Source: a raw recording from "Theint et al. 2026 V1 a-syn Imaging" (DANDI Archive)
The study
Lewy body dementias involve alpha-synuclein aggregates in cortical neurons and impaired visual perception. Thy1-jRGECO1a mice were injected in primary visual cortex (V1) with alpha-synuclein pre-formed fibrils, which seed aggregates, or a control solution, then imaged awake through a cranial window over the following months.

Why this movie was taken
It is one of many recordings of spontaneous or grating-evoked activity, not chosen for what it shows. Here an awake, head-fixed mouse faces a black screen 4 months after injection; which injection it received is not stated. Two-photon imaging of upper-layer V1; the red calcium indicator jRGECO1a brightens when neurons and their processes fire and does not report aggregates. Left: fluorescence, fixed contrast. Right: same field, dF/F above each pixel's 30th percentile in this clip, 0% black to +60% white; faint flickering grain is photon noise. The clip is a 0-59.6 s excerpt, 150 frames about 0.4 s apart, each averaging 4 raw frames taken at 10 Hz, so fast events are blurred. Pixels are 1.1 µm; each panel is about 0.41 mm wide. Frames were rigidly aligned; motion in depth and bleaching are uncorrected. No stimulus events are recorded.

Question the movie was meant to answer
What spontaneous activity do V1 neurons show at this stage after injection, in which cells and when?

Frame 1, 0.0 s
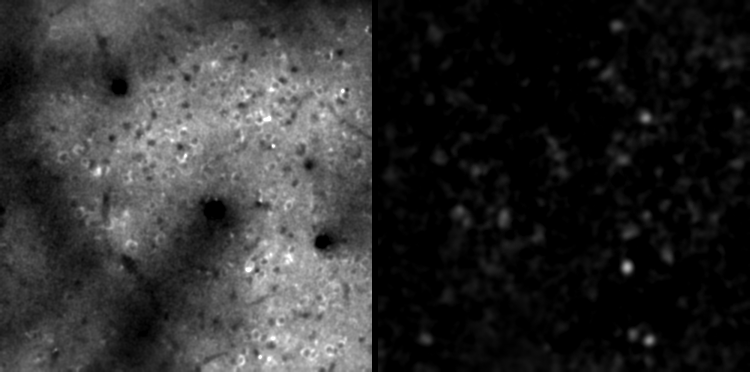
This is upper-layer visual cortex in an awake mouse, built mainly from excitatory pyramidal neurons embedded in a felt of dendrites and axons. Thy1 drives jRGECO1a mostly in such excitatory cells (PMC6181368). Many somata appear as rings because the indicator fills the cytoplasm and largely spares the nucleus, while the diffuse glow between them is neuropil. The small dark spots are probably unlabelled cells or capillaries. The large round voids are probably penetrating vessels, and the broad dim bands are probably shadows of surface vessels, where weak signal need not mean silent neurons.

When a neuron spikes, calcium enters through voltage-gated channels and jRGECO1a brightens, then decays quickly: in other Thy1-jRGECO1a mice the signal halves in about 0.11–0.18 s (PMC6181368), so a brief burst may fill only one or two of these 0.4 s frames. With only a black screen, firing should reflect recurrent cortical input and arousal or movement. Fibrils can template misfolding of the neurons' own alpha-synuclein, a presynaptic protein, and might alter excitability or transmission; this clip cannot show aggregates or which injection was given.

At the start, the network is quiet: a handful of scattered, soma-sized spots rise modestly above baseline, the clearest in the lower right half of the field, while neuropil stays near baseline. Ring cells bright in raw fluorescence are mostly dark in dF/F, so their brightness probably reflects expression or resting calcium rather than current firing.

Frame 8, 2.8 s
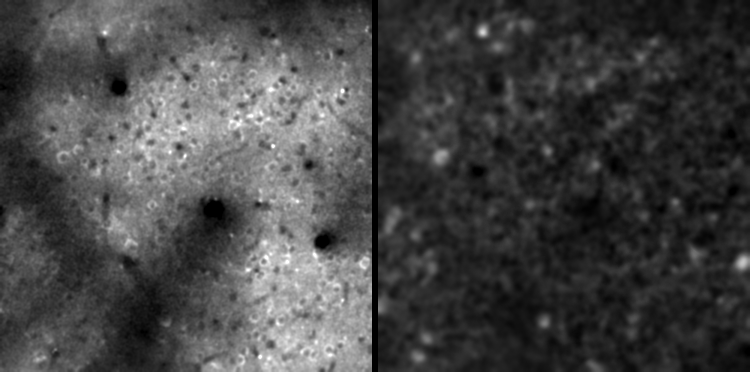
The network moves from a brief lull into sparse, shifting firing, with a diffuse lift in the neuropil. At 0.4–0.8 s nearly every cell and the felt between them sit at or below baseline. At 1.6 s a few separate neurons brighten, strongest in a soma in the upper middle that is already fading at 2.0 s, consistent with short spike bursts. The lower-right cell that was active at the start has dimmed by 0.4 s and flares again at 2.0 s, so it probably fired twice.

By 2.8 s other somata are bright, including a ring cell on the left and one at the right edge, the latter already rising at 2.4 s. Neuropil climbs in steps from 1.2 s and is about 8% above its average by 2.8 s. Shared synaptic input or a change in arousal could lift so many processes together. Vessels and inactive cells keep their profiles over the last steps of the rise, which favours calcium over depth motion, although the tissue did shift slightly as the lull ended at 1.2 s. The weakest single-frame flashes remain tentative.

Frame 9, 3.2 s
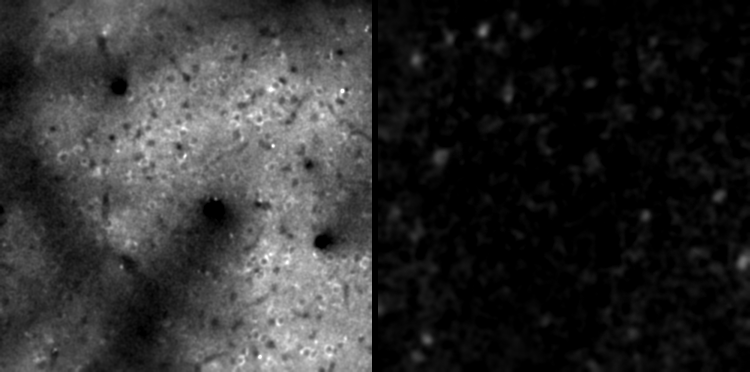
The field-wide lift in neuropil collapses within 0.4 s, by roughly 10%, leaving most of the felt of dendrites and axons at or below baseline and only a few neurons standing out. The simplest reading is that shared input ended and calcium was cleared: in other Thy1-jRGECO1a mice the signal halves in 0.11–0.18 s (PMC6181368), so one 0.4 s frame is long enough. The vessels and inactive cells keep their profiles, and static bright spots hardly dim, so a depth shift or a loss of light probably contributes little. That strengthens the earlier reading of the rise as shared input or arousal, although neither was recorded here.

The left ring cell and the right-edge cell dim but remain above their surroundings, as expected if calcium is being pumped out after a burst. Somata near the upper left and lower left, bright at 2.8 s, are weaker but still raised against the darker background, so their firing is reasonably supported. Two small spots right of centre now stand out, but a single frame cannot establish that they fired.

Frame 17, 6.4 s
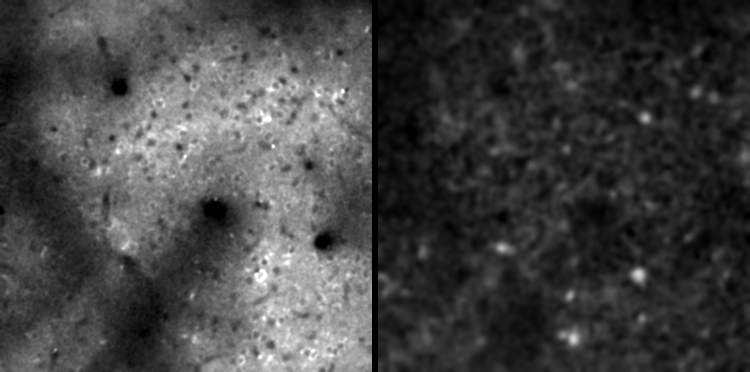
The network stays sparse, with separate neurons firing in turn, before neuropil rises again. A ring cell near the upper right edge gives the clearest transient: bright from 4.0 s, strongest at 4.8 s, mostly gone at 5.2 s, then bright again at 5.6 s and fading at 6.0 s. That fits at least two bursts, each followed by calcium clearance. A lower-middle cell rises at 4.8 s, wanes, and is strongest at 6.4 s, so it probably fired repeatedly. A lower-right cell also stays moderately elevated until 6.0 s.

At 5.6 s more somata join, including one at the right edge and one high right of centre, as neuropil lifts; at 6.0 s many of the same ring cells remain in view, which fits shared input or arousal. At 6.4 s neuropil climbs further, but several cell profiles change as the tissue begins to shift, so depth motion probably contributes and the new bright somata, even the strong lower-right one, remain provisional.

The upper-left and lower-left somata still raised at 3.2 s are gone by 3.6 s, as expected for a brief burst decaying at this indicator's usual pace.

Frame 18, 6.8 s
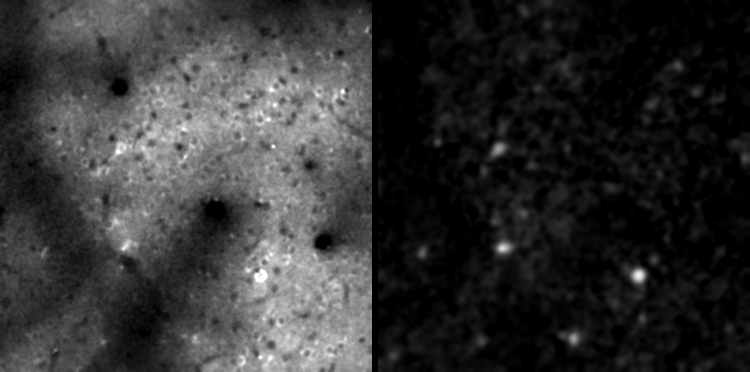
The neuropil lift ends within 0.4 s, leaving a few neurons standing out against dendrites and axons that are mostly back near baseline. The drop is probably calcium clearing as shared input ends. The tissue, which began to shift at 6.4 s, does not move back now: vessels and inactive cells keep the profiles they had, and static bright spots do not dim. Motion may have inflated the rise, but it explains little of the fall.

The provisional lower-right soma brightens further while its surroundings dim, which makes continued firing more likely. However, its dark nuclear centre fills in, so part of the gain may come from imaging a different level of the cell. A soma left of centre, beside the vessel shadow, also stays bright and even strengthens, while the lower-middle cell fades, consistent with calcium clearance after its prolonged activity. An upper-left soma newly brightens, but needs another frame. The bright upper-right spot of 6.4 s is gone, so it was either a very brief burst or motion.

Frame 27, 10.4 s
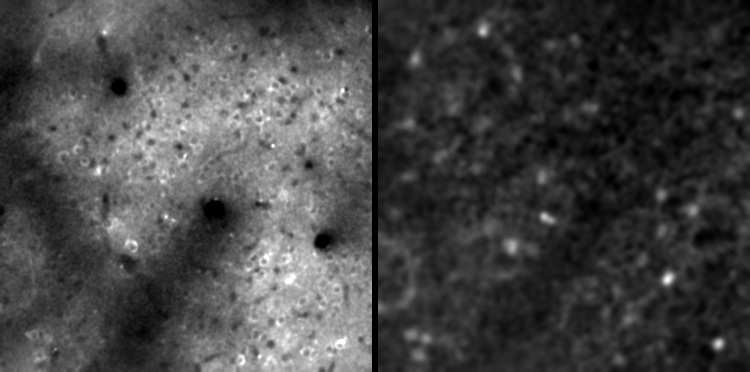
The network fires as a loose group, thins into a deep lull, then brightens across the field again, probably with help from tissue movement. At 7.2 s somata at the right edge, beside the upper-left vessel and in the right-centre brighten together, and two at the right edge and the upper-left one stay raised at 7.6 s. Several are new profiles, and the tissue is displaced from 7.2 to 8.8 s, so shared input and a depth shift cannot be separated here. The lower-right soma is still raised at 7.2 s but weaker, and the upper-left soma of 6.8 s leaves a weaker trace, both consistent with calcium clearance.

At 8.0–8.4 s two neurons burst together: a ring cell above the central vessel and another high right of centre. The second fades by 8.8 s; the first is faint then, partly raised at 9.2 s and nearly gone at 9.6 s. By 9.6 s most somata and neuropil sit at or below baseline, so little shared input is evident.

From 10.0 s neuropil and scattered somata rise, two at lower right most strongly by 10.4 s. However, the tissue steps again at 10.0 s, ring cells appear at left and curved outlines emerge in dF/F at lower left, so these new "active" cells need confirmation.

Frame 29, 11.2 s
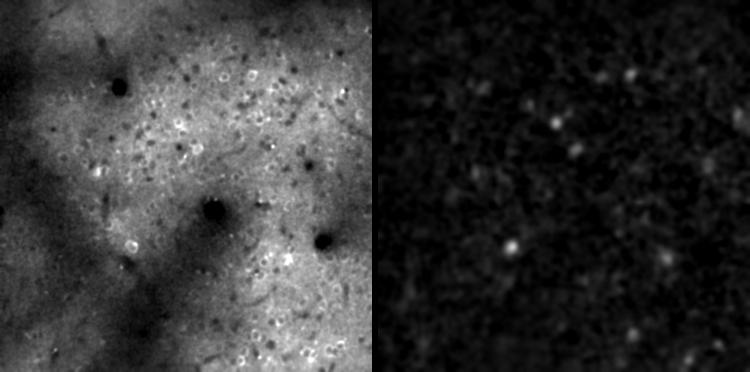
The network returns to sparse firing as the neuropil rise drains away over 0.8 s, with only a few separate neurons staying active. The best supported is a ring cell left of centre, beside the vessel shadow: its soma stays raised from 10.4 to 11.2 s while the surrounding neuropil falls toward baseline, so it probably fired repeatedly or in a longer burst. A right-edge soma also stays moderately raised throughout.

Of the two lower-right cells awaiting confirmation, the one nearest the corner is still bright at 10.8 s and faint at 11.2 s, as expected for a brief burst and calcium clearance. The other rose over two frames and is gone by 10.8 s; that is brisk, but within reach of this indicator in Thy1 mice, so a short burst remains likely. An upper-middle soma flashes at 10.8 s and leaves a faint trace at 11.2 s, again like a brief burst.

The lower-left curved outlines disappear by 10.8 s, yet most of the tissue stays at its 10.0 s position while the neuropil drains. Motion therefore probably helped the rise more than the fall. The cells newly bright at 11.2 s, including two above the central vessel, remain provisional, though one of those two also burst at 8.0 s.

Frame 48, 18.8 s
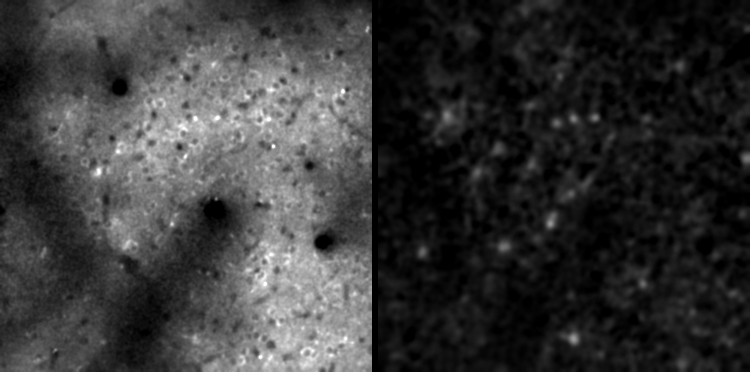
The network continues in rotating firing, with loose groups separated by a deep lull at 13.2–13.6 s. At 11.6 s the ring cell high right of centre flares strongly. A soma in the upper left is brightest at 12.0 s, still strong at 12.4 s, and leaves a faint remnant at 13.6 s, which fits a burst followed by calcium clearance. The right-edge soma also brightens at 12.4 s, is dark by 13.6 s and returns at 16.0–16.4 s, so it probably fired more than once.

At 14.0 s several distant somata brighten together as neuropil recovers. Shared input could recruit them, though the tissue slips sideways by about half a micrometre then. From 14.8 to 15.2 s two ring cells, one high right of centre and one above the central vessel, brighten well beyond their 11.2 s levels, then fade by 16.4 s. Their repeated transients make it likely that both really fire.

Other somata take over: a lower-right one is strongest at 17.6 s and decays through 18.4 s, and two on the left peak at 18.0 s and fade over the next 0.4–0.8 s. At 18.8 s line-like profiles and a row of spots smaller than somata appear as the tissue slips, suggesting shifted processes or vessel edges more than new firing.

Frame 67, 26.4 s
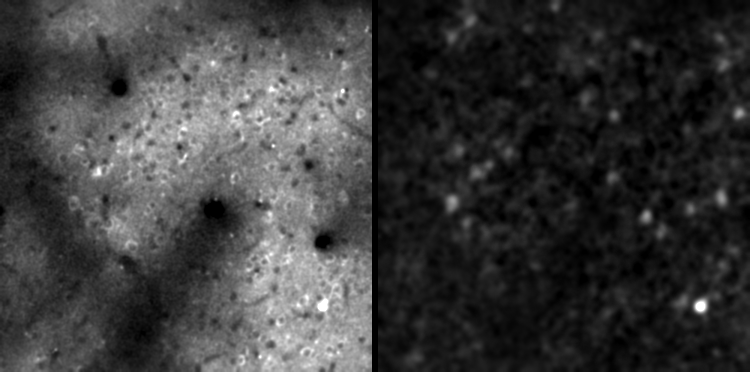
The network comes closest so far to firing as a group, then falls into a lull before sparse activity returns. At 20.0 s at least four upper-left somata, a strong left soma and several cells right of centre brighten together over raised neuropil, and several stay raised at 20.4 s. Shared input or a brief arousal change could recruit them. However, the tissue has been displaced since about 18.4 s and new ring cells come into view beside the upper-left vessel, so a depth shift probably exaggerates this apparent synchrony.

The left soma and one just right of centre are the best supported: both remain visible but weaker at 21.2 s, as expected for calcium clearing after a burst. The upper-left group is gone by then, while other neurons brighten, including one at upper right.

By 23.2–23.6 s nearly all somata and neuropil sit below baseline, and they are only beginning to recover at 24.0 s. One neuron above and left of the central vessel bursts strongly at 24.4 s, and one right of centre at 26.0 s, while neuropil is still low. At 26.4 s neuropil lifts, the left soma is raised again, and a lower-right neuron flares far above the rest. Its strength suggests a vigorous spike burst; its filled centre could reflect nuclear calcium, a different optical level or display saturation.

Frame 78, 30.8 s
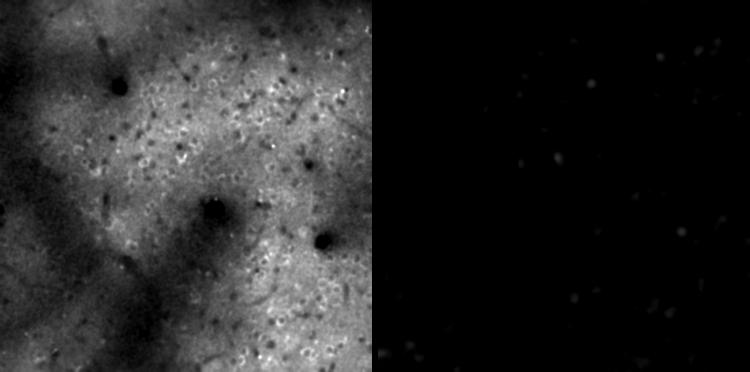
Neurons keep firing sparsely, one after another, then the network falls into a near-complete lull. Two separate somata on the left, about 40 µm apart, burst in quick succession. The lower one, already raised at 26.4 s, peaks at 26.8 s and is nearly gone by 28.0 s. The upper one is brightest at 27.2 s, weaker at 28.0 s and gone by 28.8 s. A third cell close to the lower one brightens at 29.2 s. A ring cell just above and left of the central vessel rises at 29.2 s, peaks at 29.6 s, and leaves only a faint remnant by 30.8 s, one burst followed by calcium clearance.

The lower-right flare of 26.4 s falls to a little over half at 26.8 s and is gone by 27.2 s. That is the orderly decay expected after a brief burst, which supports real firing.

Neuropil lifts at 29.6–30.0 s, and at 30.4 s several more somata flash. Almost the whole field then drops about 10% by 30.8 s. The vessels and inactive cells keep their profiles and static bright spots do not dim, so shared input probably ended. The dF/F floor hides anything weaker, so this does not prove silence.

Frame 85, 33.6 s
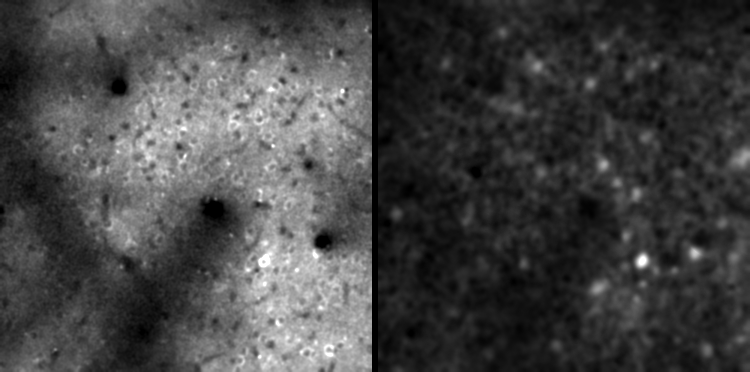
The network climbs out of its lull over about a second, returns to sparse firing, then has its right half brighten together. Neuropil recovers first on the left (31.6 s) and across the field by 32.0 s, probably as synaptic input returns, since vessels and inactive cells keep their profiles meanwhile.

Single neurons fire in turn. A soma high right of centre is raised at 31.6 and 32.0 s, then gone. At 32.8 s a cell above and right of the central vessel peaks, and the lower-right corner cell is raised and then fades, as expected for bursts and calcium clearance. An upper-middle soma and one below and left of the strong new cell stay raised from 32.8 to 33.6 s, suggesting repeated spiking.

At 33.6 s a ring cell right of the central vessel's shadow flares strongest. Its cytoplasm brightens around a still-dark nucleus, which favours a real burst. Neighbours rise too, including a spot bordering the right-hand vessel, and neuropil jumps by about 6%. The surrounding inactive structure does not shift, so shared input is the more likely cause of this group activation, though a single frame leaves the weaker cells provisional.

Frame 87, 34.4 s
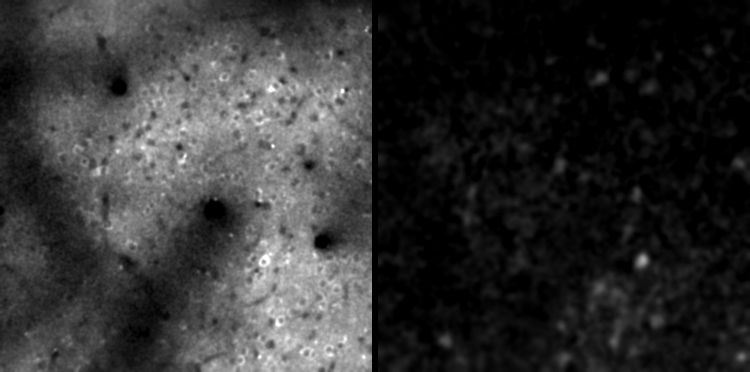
Three neurons carry most of the firing before the network enters another lull. The ring cell right of the central vessel's shadow stays near its peak at 34.0 s and is weaker but still the brightest at 34.4 s. That confirms the burst suggested at 33.6 s, with calcium now probably being cleared. A soma above it, just right of the central vessel, peaks at 34.0 s and leaves a faint remnant, consistent with its own brief burst slightly later. The right-edge soma follows a similar course, though its outline shifts, so neighbouring cells or depths may be mixed there.

The spot bordering the right-hand vessel is weaker at 34.0 s and gone by 34.4 s, which fits a brief burst and clearance.

Neuropil reaches one of its highest levels at 34.0 s, then drops about 10% by 34.4 s, most deeply across the upper field, while a weak patch persists below the ring cell. Shared input probably ended: in other Thy1-jRGECO1a mice the signal halves in 0.11–0.18 s (PMC6181368), and here vessels and inactive cells keep their profiles. Static bright spots dim slightly, so a small loss of light may exaggerate the fall.

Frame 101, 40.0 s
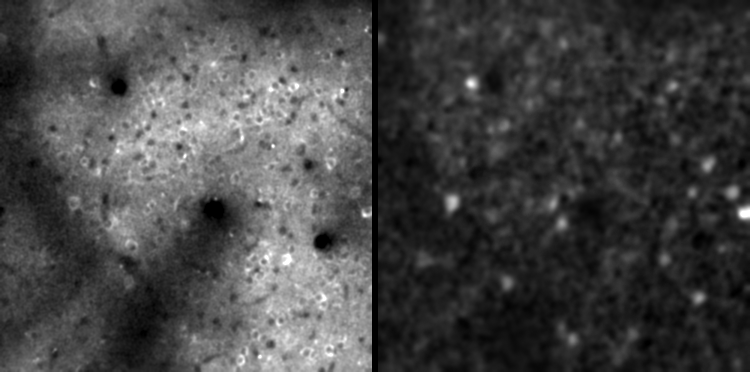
The network stays mostly in its lull for about three seconds, then two nearby neurons burst together, and finally the whole field brightens. The ring cell right of the central vessel's shadow is nearly back to baseline by 35.2 s, completing the rise and clearance followed since 33.6 s. A right-edge soma flares at 34.8 s, and after that only isolated somata rise, including one at lower right at 37.2 s that is gone by 38.0 s.

At 38.0 s two cells between the left shadow and the central vessel, about 40 µm apart, flare strongly; the upper one was already raised at 37.6 s. The upper cell is still bright at 38.4 s and then gone, while the lower leaves a remnant to 39.2 s, which favours real bursts followed by calcium clearance. Shared local input could explain their timing, though one coincidence does not show they are connected. A lower-right corner cell follows at 38.4–38.8 s.

At 40.0 s neuropil rises across the field and scattered somata brighten, most strongly at the right edge and beside the upper-left vessel. Returning input or arousal is possible, but ring cells and a curved process newly appear in raw fluorescence and the tissue clearly steps in depth, so the shift probably inflates this group activation.

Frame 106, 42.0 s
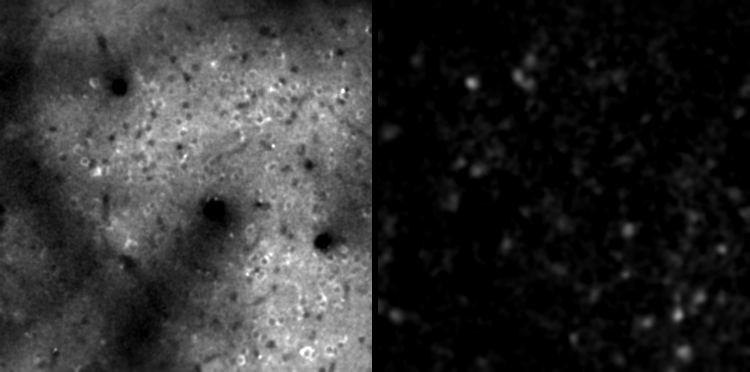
The network shows a loose, staggered group of bright neurons for almost two seconds before the field darkens. The soma beside the upper-left vessel stays bright from 40.0 to 41.6 s and remains visible at 42.0 s, while the left soma holds until 41.6 s and then nearly disappears. Both came into view when the tissue stepped in depth at 40.0 s, and that new depth is held through 41.6 s and only partly given up by 42.0 s, so repeated spiking and a held shift explain their steadiness about equally well. The right-edge soma fades by 40.8 s although the depth is unchanged, as expected for a brief burst.

Other cells join later: a lower-right soma peaks at 40.8 s and declines, its neighbour toward the corner follows a similar course, and another lower-right cell flares at 41.6 s and weakens at 42.0 s. These rise and fall within the held depth, so they probably fired. Just right of the upper-left vessel, a crescent strengthens to 41.6 s, perhaps cytoplasm around a nucleus cut off-centre, or a shifted process.

Neuropil stays modestly raised until 41.6 s, then drops by 6–7% at 42.0 s with little change in cell profiles. Shared input probably ended, and the active somata dim with it at the pace of normal calcium clearance.

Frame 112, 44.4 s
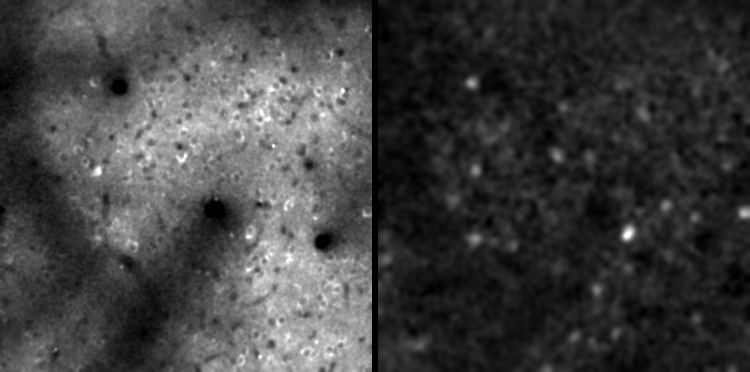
The network keeps firing sparsely through a lull, then one neuron bursts as the neuropil recovers. At 42.8 s dendrites and axons sit almost everywhere at or below baseline, yet separate somata stand out, including three in the upper right. Two of these were already raised at 42.4 s, and two leave faint traces at 43.2 s, which fits staggered brief bursts and calcium clearance. Some neurons therefore probably fire even while the surrounding felt is dark.

A second left soma, about 40 µm above the one that was bright until 41.6 s, is raised from 42.4 s and holds to 44.4 s, so repeated spiking is likely; it is the same cell that burst at 27.2 s. The soma beside the upper-left vessel waxes and wanes, perhaps by intermittent firing or as the tissue settles.

A ring cell just right of the central vessel is weakly raised from 42.0 s, then flares at 44.0 s and stays bright at 44.4 s, favouring a strong burst. Neuropil rises with it, most simply from returning input, although the tissue slips sideways by about half a micrometre at 44.0 s. The new right-edge flash remains unconfirmed.

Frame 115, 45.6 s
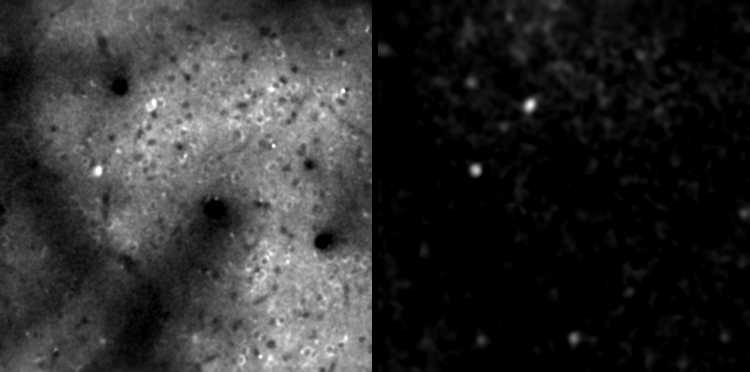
The network fires in a staggered sequence as the neuropil lift persists, then two neurons brighten while most of the surrounding felt goes dark. The right-edge flash is now better supported: that soma peaks at 44.8 s, weakens at 45.2 s and is faint by 45.6 s, consistent with a burst and calcium clearance. The cell below it fades too, and so does the soma beside the upper-left vessel, after peaking at 44.8 s. A lower-middle soma peaks later, at 45.2 s.

The ring cell right of the central vessel drops to less than half by 44.8 s and is gone by 45.2 s, an ordinary decay for jRGECO1a once a burst ends.

By 45.6 s neuropil has fallen by about 7%, leaving only a weak residue in the upper field. Cell and vessel profiles change no more than usual and static bright spots hardly dim, so ending input is the likelier cause. Against this dimming, the upper of the two left somata strengthens and an upper-left neuron flares, in raw fluorescence as well, which favours firing, though the new flare is seen only once.

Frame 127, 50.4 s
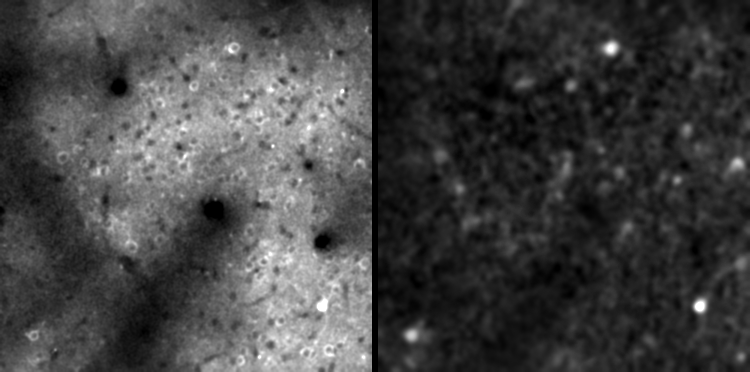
The network keeps firing in scattered turns while the neuropil see-saws between deep lulls and brief rebounds, then recovers with several strong single-cell flares. The upper-left neuron of 45.6 s is still bright at 46.0 s and leaves only a trace at 46.4 s, and the upper left soma weakens, consistent with bursts followed by calcium clearance. The lower left soma flashes at 46.0 s. A lower-left corner soma then flares at 46.4 s and leaves a remnant at 47.2 s, another likely burst.

Nearly everything falls below baseline at 47.6 s and again at 49.6 s, each about 11% under the average. Between them neuropil rebounds at 48.0 s, mainly in the upper right and without strong somatic firing, and again at 48.8 s. Fluctuating shared input could do this, but the tissue also shifts at the sharp rebounds of 48.0 and 50.0 s. One lower-right corner soma stays raised at 49.2–49.6 s, which favours real firing there.

By 50.4 s an upper-middle ring cell brightens around its dark nucleus, a lower-left ring cell near the earlier one stays bright from 50.0 s, and a lower-right soma flares along with a thin process below it, as expected if calcium also enters its dendrite. A curved line near the right edge emerges too, perhaps moved into focus.

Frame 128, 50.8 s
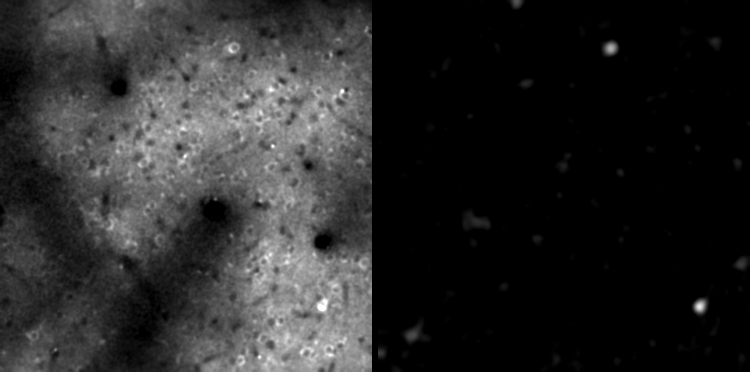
Two neurons carry nearly all the visible signal as the rest of the network drops into another lull. The upper-middle ring cell and the lower-right soma both stay bright at 50.8 s, though weaker than at 50.4 s, while dendrites and axons around them fall below baseline. This supports real spike bursts in both, with calcium now probably being cleared. The upper-middle cell is the stronger case, because its cytoplasm still surrounds a dark nucleus.

The lower-left ring cell keeps a weak remnant, which fits clearance after a burst that was already under way at 50.0 s. The right-edge soma nearly disappears, and the curved line below it is gone except for a spot at one end, so that line was probably a process or vessel edge moved briefly into focus.

Neuropil falls by about 13% in 0.4 s, the largest single drop so far. In other Thy1-jRGECO1a mice the signal halves in 0.11–0.18 s (PMC6181368), so ending input could account for much of it. However, static bright spots dim too, by several per cent, so lost light or a slight shift probably deepens this particular lull.

